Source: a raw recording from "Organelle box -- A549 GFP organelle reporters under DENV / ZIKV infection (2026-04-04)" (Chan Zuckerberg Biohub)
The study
Live human lung adenocarcinoma cells (A549), each well carrying one GFP-tagged organelle marker, were imaged in 3D every 6 h on a spinning-disk confocal, either uninfected or infected with Dengue or Zika virus, generally one well per condition.

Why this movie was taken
It is one of 8 fields from the Dengue well (C2) of the NCLN line, in a collection that allows organelles to be compared across conditions; it was not chosen for what it shows. Left: GFP-tagged NCLN, an endoplasmic reticulum marker, as a maximum projection that may not span the cells' whole depth (gamma 0.7, fixed contrast; the brightest parts can saturate). Right: label-free phase of the same field, one plane. Five frames, at 0, 6, 12, 18 and 24 h after the first frame; scale 0.352 µm per pixel. Filming began a few hours after virus was added; the dose is not given. No channel reports which cells are infected. Cells can move, divide or detach unseen between frames. Bleaching, drift and focus are uncorrected. Fields of one well may overlap and are not independent replicates.

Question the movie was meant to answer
In a well given Dengue virus, what happens over 24 h to the NCLN-GFP signal and to the shape, number and condition of the cells, if anything?

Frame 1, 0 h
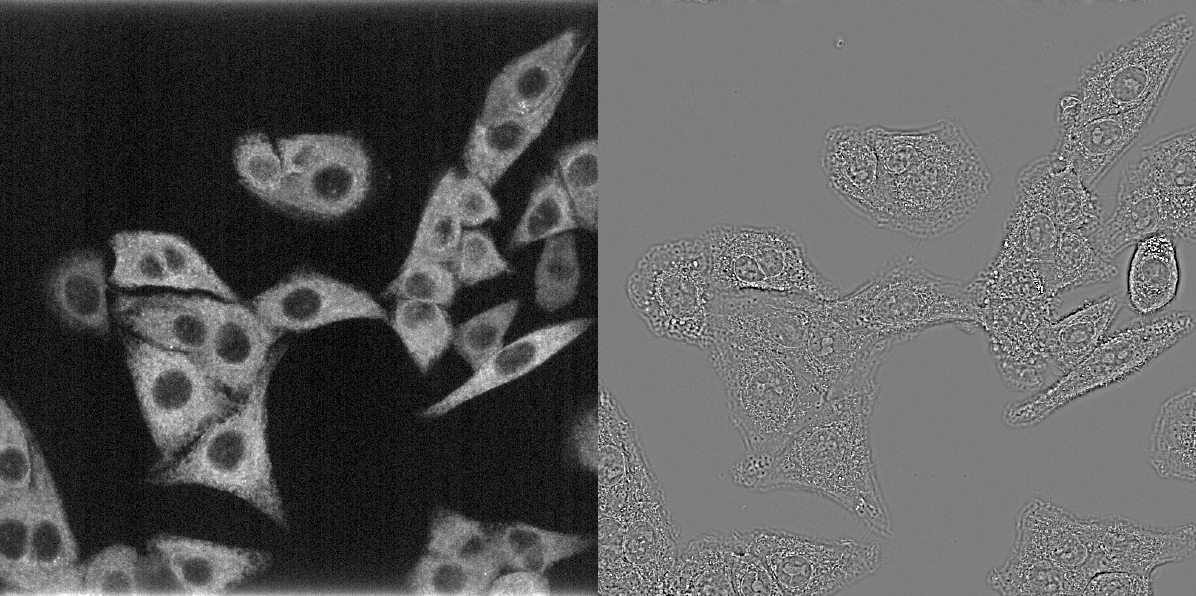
These A549 cells are lung adenocarcinoma cells, epithelial in origin, growing as loose islands with open substrate to spread and divide into. Their tagged protein, nicalin (NCLN), sits in the endoplasmic reticulum membrane. In other work it partners with TMEM147 and NOMO beside the Sec61 channel, helping ribosomes insert proteins that span the membrane several times. That matters here because dengue, a positive-strand RNA virus, threads its polyprotein through the ER membrane and folds that membrane into replication compartments. The movie therefore asks whether infection redistributes or depletes this ER component, and whether the cells survive.

At this point, a few hours after virus was added, the ER looks ordinary: NCLN spreads as a fine, nearly continuous meshwork from around each nucleus toward the cell edges and is excluded from the nuclei, with only a few small bright spots and no large perinuclear mass. Most cells are flat and well attached, with intact nuclei and nucleoli in phase. One cell in the upper part of the left island appears to contain two nuclei. An oval, strongly refractile cell in the right-hand group has dimmer NCLN; it may be preparing to divide, loosely attached or stressed. Nothing yet distinguishes infected from uninfected cells, which could simply reflect early infection or few infected cells.

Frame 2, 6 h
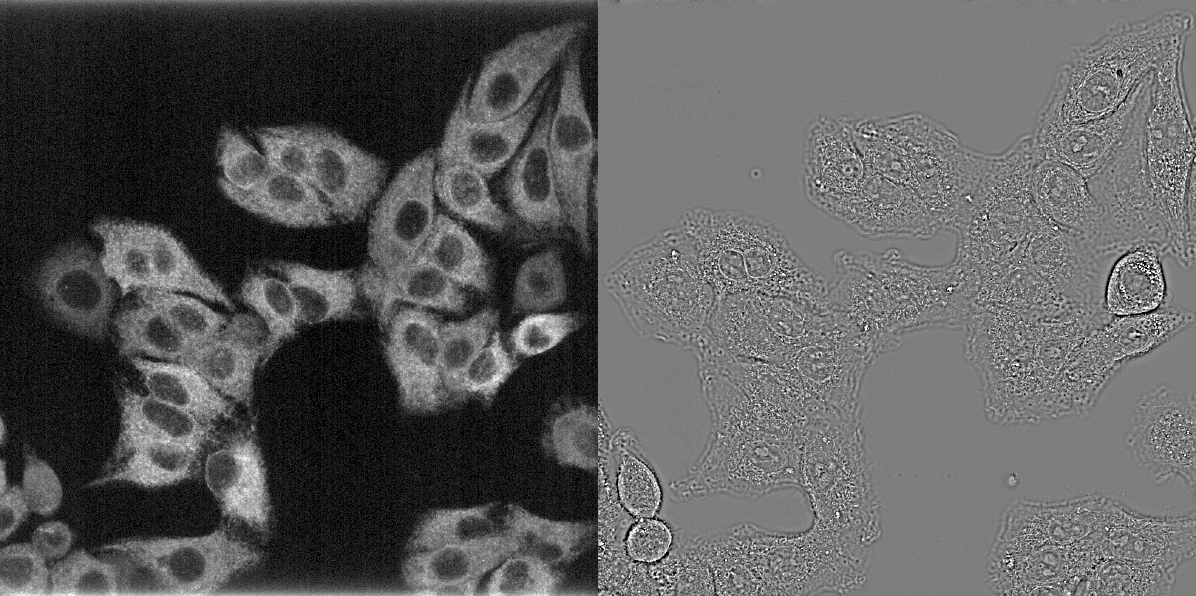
The cells are still growing: by 6 h the islands hold more nuclei and have spread into one another. The bridge between the left and right islands, which held one large nucleus, now holds two smaller ones side by side. The upper cluster and the lower left island have also gained smaller nuclei, probably through divisions between frames, though migration could contribute. Dengue has therefore not visibly stopped proliferation here.

In most cells, NCLN remains an extended meshwork around dark nuclei. One cell at the lower edge of the left island now concentrates it beside its nucleus. Early ER remodelling could do this, but so could ER piled up where the cell is thicker.

The refractile cell on the right is still rounded, dim and nucleated, so the earlier suggestion that it was preparing to divide is less likely; poor attachment or stress fits better. Two more refractile cells, at lower left, could be mitotic, newly divided or detaching.

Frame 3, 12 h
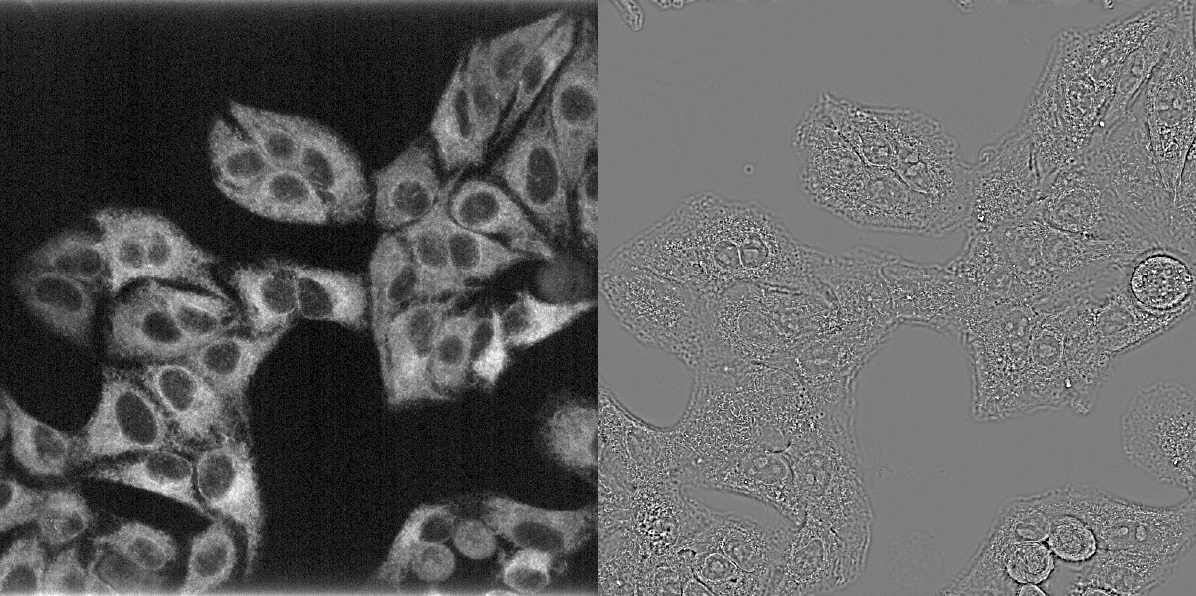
The population is still growing at 12 h, with no visible dengue-induced collapse of cells or ER. At the left edge, the dim cell with one large nucleus has been replaced by equally dim cytoplasm around a large nucleus and at least one smaller one. A division is the likely reason, since daughters would share the parent's low NCLN level, which suggests uneven reporter expression rather than viral depletion. The refractile cells at lower left are gone and flat, attached cells occupy that area, so they probably respread, although detachment or migration is possible.

NCLN still forms a meshwork, with clearer rims at several nuclei, where the outer envelope is continuous with the ER; focus could contribute. The lower-edge cell still holds its ER unevenly, with NCLN about three to four times brighter on one side of the nucleus than on the other, so its lopsided ER has lasted since 6 h. The two bridge cells now mirror each other, nuclei against their shared border and most ER on the far sides. Sister cells can inherit such polarity from division, so this need not be viral. Several cells have newly rounded in the lower right group; two are filled by NCLN without a clear dark nucleus, suggesting mitosis or recent division, but rounding from stress remains possible. The older refractile cell stays round and dim.

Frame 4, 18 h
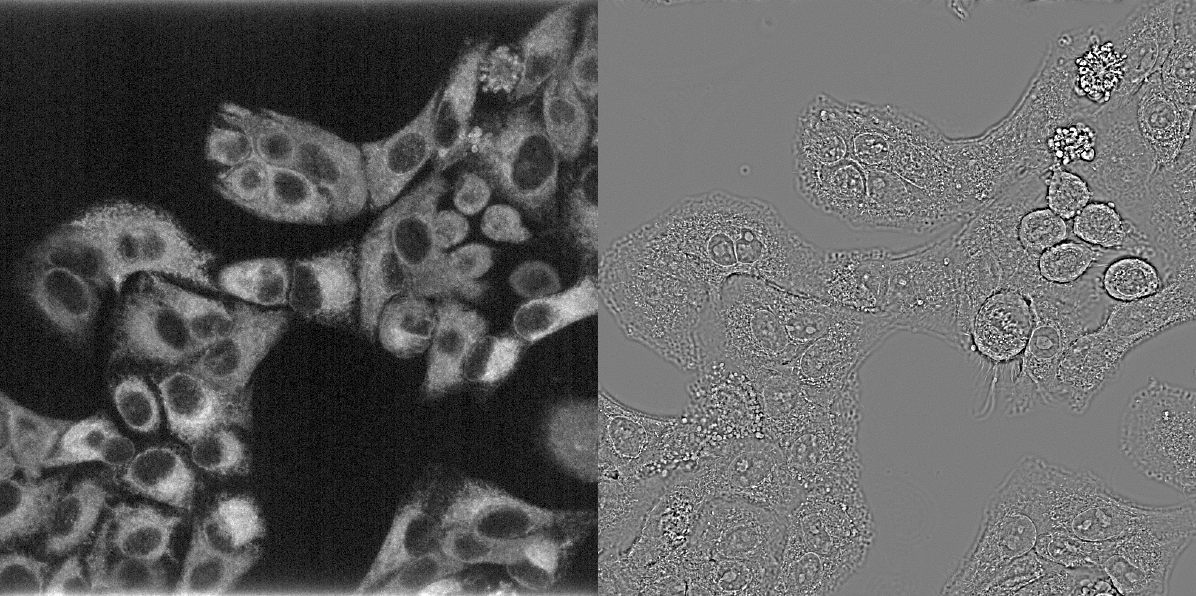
The ER now lies to one side of the nucleus in more cells, while other cells die and others apparently divide. Lopsided ER was already present in the bridge pair and one island cell; now about a third of the nuclei that can be outlined have NCLN at least twice as bright on one side, against about a tenth at 12 h. The masses are clearest in the lower left island, the bridge and the lower edge of the right group. Uninfected fields filmed in parallel show this in only about 7% at the same time, so crowding or culture age alone is a weaker explanation, although two other fields of the dengue well show less than this one. Dengue and Zika are known to gather ER into perinuclear replication compartments, for Zika rising from about 16 h after infection (PMC10754076), so a viral contribution is plausible. The masses here are broad, and general ER stress or inherited polarity could also make them. NCLN-dark margins over spread cytoplasm also occur in uninfected cells, so they are not a viral sign. Cells in the upper cluster keep a more extended ER.

Two cells in the upper right have broken into clustered blebs, consistent with apoptosis. In the right group, a large rounded cell held by retraction fibres, with no clear nuclear outline, is probably in mitosis, and four small round cells beside the long-rounded dim cell may be two pairs of new daughters, though stress is possible. The rounded lower-right cells have given way to flat ones, favouring division and respreading there.

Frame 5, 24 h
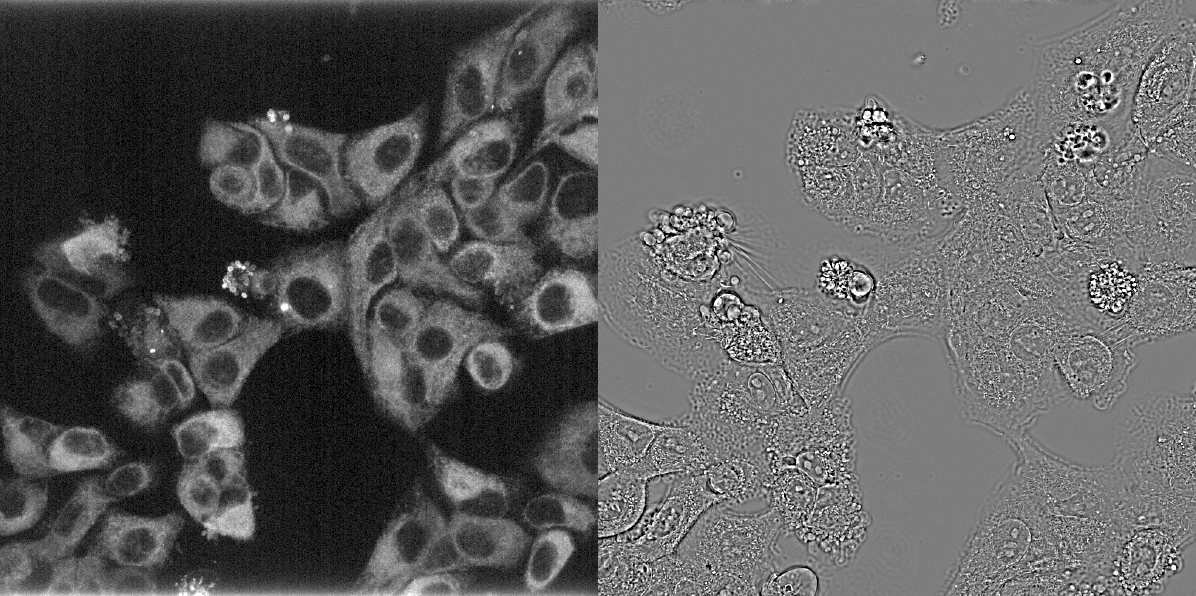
Cell death is now spreading through the islands, while most cells remain attached and intact. In the left island, a cell with two nuclei and extended ER at 18 h has apparently contracted into a blebbing mass trailing retraction fibres, and a neighbour below it is breaking up. The left-hand bridge cell has probably become the cluster of NCLN-bright rings there, consistent with apoptotic blebs enclosing fragmented ER. With others in the upper cluster, at right and at the lower border, about eight cells or remnants are now blebbed or contracted, against two at 18 h. Two other fields of the dengue well show similar blebbing, whereas three uninfected fields show little, so dengue-induced apoptosis is the leading explanation. With one well per condition and no infection marker, it is not proven for any cell. Growth has also slowed: the area covered by NCLN has hardly changed since 12 h, while a comparably sparse uninfected field kept spreading.

NCLN is not generally lost. Its mean signal in covered areas is about a fifth below 0 h, but uninfected fields also fall by about a tenth, so bleaching, focus or cell shape could explain much of this. Dense one-sided masses persist in the lower left, but the surviving bridge cell now has ER around nearly its whole nucleus. The gathering can therefore reverse, and it does not reliably precede death. The small round cells at right have been replaced by flatter ones, favouring respreading, and the right and lower groups now touch.

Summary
These A549 cells use NCLN in the ER membrane, where other work places it beside Sec61 helping ribosomes insert multi-span proteins (PMC9630114). Dengue depends on that same membrane to process its polyprotein and build replication compartments. At 0 h the cells formed loose islands, with NCLN in a continuous meshwork around dark nuclei. Through 6 and 12 h the islands gained nuclei, from roughly 34 to about 50, and joined, most likely through division with some migration. The ER stayed extended in most cells, although one island cell and then the bridge pair became lopsided. By 18 h about a third of the outlined nuclei had NCLN mainly on one side; two upper-right cells had broken into blebs, consistent with apoptosis, while another cell was probably in mitosis. By 24 h about eight cells or remnants were contracted or blebbed, but most cells remained attached with NCLN present, and the number of nuclei had changed little since 12 h. Some kept one-sided ER masses, while the surviving bridge cell had ER around nearly its whole nucleus again. One-sided ER became common late and death appeared late, as growth slowed but did not stop.

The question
The movie answers this partly. It shows clearly that NCLN was not generally lost, that cell number rose through 12 h and then levelled off, that one-sided ER was commonest at 18 h, and that blebbing death appeared at 18 h and increased by 24 h. Against three uninfected fields of this line, the late death, slowed growth and excess of one-sided ER stand out: about 7% of outlined uninfected nuclei were one-sided at 18 h, and little new blebbing appeared. The modest dimming of NCLN does not clearly stand out, since uninfected cells also dimmed. Two other dengue fields also showed blebbing, but less one-sided ER. This favours a dengue effect without proving it, because there is one well per condition, infected cells are unmarked, and starting density differed between fields. At least one death may have had an earlier origin, because the cell at right was already rounded and dim at 0 h. The projection and unseen 6 h gaps also limit claims about ER amount and individual fates.

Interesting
The two bridge cells, probably sisters born by 6 h, held mirror-image ER masses at 12 and 18 h, with nuclei close together and ER on the far sides. By 24 h one had apparently died and the other had redistributed its ER. Polarity shared since division, rather than infection, may shape this gathering, and it did not decide survival. Confidence is moderate; film every 10 min with infection and caspase reporters.

The upper-right blebbed corpses persist in phase at 24 h as fewer, larger bodies, but little NCLN signal remains with them. Their phase contrast has inverted, so they probably now lie outside the focal plane, which could explain the weak NCLN and altered shape; engulfment by neighbours remains possible. Confidence is low; image the full depth with neighbour membranes and acidic compartments labelled.

The long-rounded dim cell stayed round and about half as bright as nearby round cells through 18 h, and a blebbing body occupies nearly its position at 24 h. It may be a poorly attached cell that finally died, independently of dengue. Confidence is moderate; track similar cells in uninfected wells, then stain for viral antigen.

